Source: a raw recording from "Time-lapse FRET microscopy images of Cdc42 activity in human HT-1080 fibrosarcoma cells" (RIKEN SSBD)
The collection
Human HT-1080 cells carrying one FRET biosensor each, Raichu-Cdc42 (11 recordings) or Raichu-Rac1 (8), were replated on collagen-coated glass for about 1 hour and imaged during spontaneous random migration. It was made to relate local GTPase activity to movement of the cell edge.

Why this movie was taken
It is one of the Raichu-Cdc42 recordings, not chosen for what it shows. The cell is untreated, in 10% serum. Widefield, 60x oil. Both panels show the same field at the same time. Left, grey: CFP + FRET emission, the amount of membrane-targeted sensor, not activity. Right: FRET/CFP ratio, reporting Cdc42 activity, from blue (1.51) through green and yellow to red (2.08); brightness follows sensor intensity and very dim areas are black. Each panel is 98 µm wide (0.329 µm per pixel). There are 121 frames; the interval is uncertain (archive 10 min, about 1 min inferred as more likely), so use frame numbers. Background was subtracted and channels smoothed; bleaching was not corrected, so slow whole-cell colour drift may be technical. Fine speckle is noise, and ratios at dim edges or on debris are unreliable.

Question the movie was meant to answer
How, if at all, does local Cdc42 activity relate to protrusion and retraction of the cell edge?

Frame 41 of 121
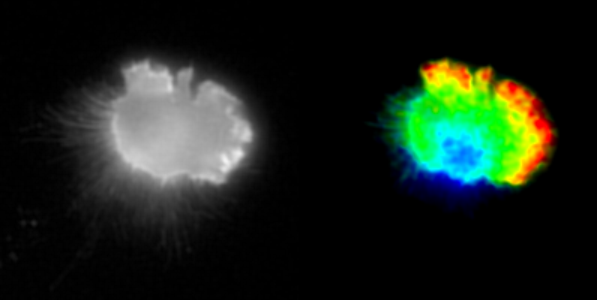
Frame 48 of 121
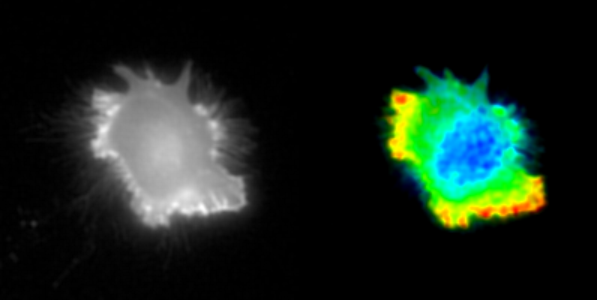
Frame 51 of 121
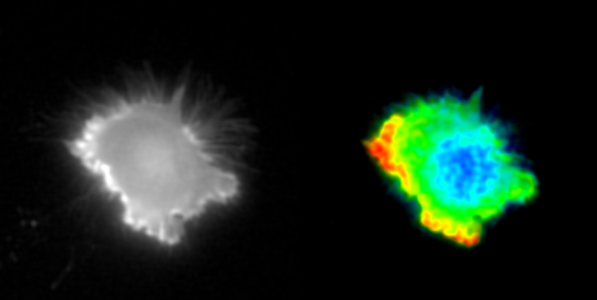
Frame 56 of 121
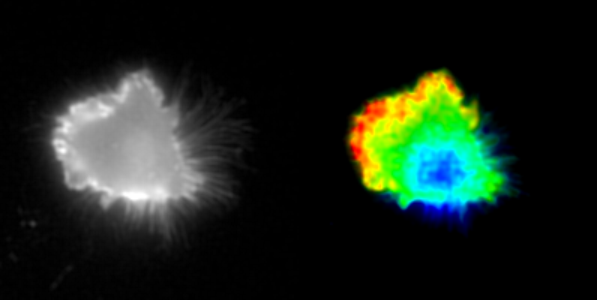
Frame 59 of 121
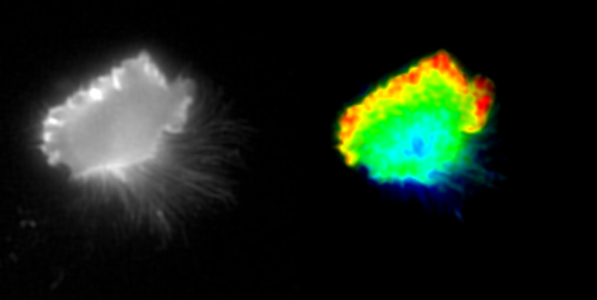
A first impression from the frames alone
Each side regains the front at a fairly regular interval of roughly 19–24 frames. Seen in frames, by eye: the right side dominates near frames 41, 63, 82–83 and 107; the lower edge near 48, 71, 90 and 112–114; the left near 51, 75 and 96. Most spacings are about 19–25 frames. The skipped top step at 76–79 did not obviously disturb the next visits. The first cycle looks slower (right side near 10–14, then 41). Inference: a refractory or recovery time, perhaps from GAPs, adhesion turnover or membrane tension, could set a cycle time even without perfect rotation. The real period is unknown because the frame interval is uncertain, and three or four cycles in one cell are too few to prove rhythm.

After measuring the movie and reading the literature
Cell front circles the edge every ~22 frames
In one of four crawling cancer cells examined, the protruding, Cdc42-active front ran mostly clockwise round the cell about once every 22 frames for three to four laps, so each side got it back on schedule; no separate recovery clock on each side was shown, and the other three cells did not share the regular circling.

What could not be tested comes first. No experiment here blocks or diverts the front, so whether each side has its own recovery time is unknown, and no molecular cause was examined.

What is seen is in one cell of four. From about frame 39 its protruding edge, carrying the highest Cdc42 ratio, ran mostly clockwise round the cell for about three and a half laps. In fixed angular sectors, ratio peaks returned every 21.6 ± 2.4 frames and edge-velocity peaks every 22.1 ± 3.3. The reader's visit frames are therefore right, though velocity intervals span 16-26. The ratio autocorrelation has a second peak of 0.34 at lag 23, matched by none of 300 non-rotating surrogates; velocity is weaker, 0.16 at lag 22, p 0.02. Peak-detection settings, rim depth, origin and the jump frames do not change this.

The simplest account is transit of a travelling wave. The angle-lag map shows one slanted ridge closing a circle at about lag 23, with a clockwise bias unlikely by chance (p 0.007 ratio, 0.027 velocity). If a front circles the cell, every side regains it once per lap, without a timer on each side. When the direction changed early in the movie, returns were unequal. I put this account at about 60%.

Several measurements go against it or limit it. Frames 1-38 show neither handedness nor a 22-frame peak, and frames 1-60 peak at lags 32-34. At frames 75-80 the left front faded while a right one rose, without simply passing over the top, yet the right side was on time. That one event fits local recovery or a whole-cell seesaw; step-timing tests could not separate them. Ratio spectral concentration was not significant. The p values follow choice of this movie by eye.

None of the three other movies repeats it, and none has significant handedness. Cell01 and cell09 have weak autocorrelation bumps at lags 16-19 in one channel each; cell11 has none above zero, though its slow ratio peaks looked regular at about 34 frames under some settings. A shared period is not supported.

Processing (background subtraction, smoothing, ratio recovered from display colour) is unlikely to create a pattern also present in the outline; missing frames could shift single intervals. The nearest paper opened, PMC4669460, the matched source, already reports lateral protrusion waves in back-and-forth HT-1080 cells and plots autocorrelation maps. What is left is one lap time in one cell, about 22 min only if frames are 1 min apart. PMC3914813 already describes nearly regular refiring of excitable edges. It is a new case of a known kind.

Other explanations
1. Local refractory or recovery time per side (reader's inference). For: right on time through the single 75-80 interruption; quarter steps anticorrelated (-0.43), own-interval SD 3.4 against 5.2 expected for independent steps. Against: shuffling the same steps is as tight in 23% of cases, and peak jitter alone gives such compensation; the early reversal made returns unequal. Most excitable waves contain a refractory phase, so it may coexist. About 15% as the main pacemaker, untested.

2. Whole-cell seesaw or oscillating mode (area or tension conservation) with a rotating bias. For: at 75-80 one pole falls as the other rises; the dipole nearly vanishes at frame 79. Against: a pure seesaw predicts a standing pattern, but the ridge travels. About 15%.

3. Chance run of persistent noise in a cell picked by eye. For: 1 of 4 cells, 3.5 laps, absent in frames 1-38. Against: surrogates for ratio. About 7%.

4. Imaging, drift or display artefact. Against: outline and ratio agree; origin, rim depth and jump frames do not matter. About 3%.

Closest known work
Nearest: PMC4669460 (opened), the matched source. Same: HT-1080, Raichu-Cdc42, lateral protrusion waves, speed per cell, activity following protrusion. Left as new: only the number, about 22 frames per lap for 3-4 laps in one cell.

PMC3914813 (opened, passages): model of transient lamellipodia; cites lateral waves round spreading cells and a lamellipodium travelling round a circular PAK3-depleted Drosophila cell; says a noise-driven excitable edge can refire, almost as regularly as an oscillator, once its refractory period ends; cycles about 10-18 min. Nearest for the refractory idea; other cells, no Cdc42 readout.

PMC2573959 (opened, passages): same cells and sensors, 1 min frames, wandering cells; no period in the passages read.

PMC7380942 (opened, passages): RhoA/Rac1 oscillations and front-to-rear waves in polarised cells, about one burst per min and a 45 min movement cycle.

PMC6705860 (opened, passages): microglial ruffles and dorsal waves, 6 s and 2 min.

PMC3305346 (not opened, abstract only): travelling shape waves in Dictyostelium.

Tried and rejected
Dipole-angle passage counting with a drifting-rotation bootstrap: rejected, because the dipole nearly vanishes and flips at frame 79 and the unwrapped angle loses a lap (false 34-frame turn; intervals of 40-45). Permuted-step and jitter tests: do not separate a timer from rotation. Interval CV as a sole criterion: rejected, since cell11 passes at some settings without an autocorrelation peak. Centroid path: only a weak orbit peak, 0.11 at lag 24. Two scripts crashed and were rerun. Cdc42_cell02 and Rac1_cell01 could not be opened.

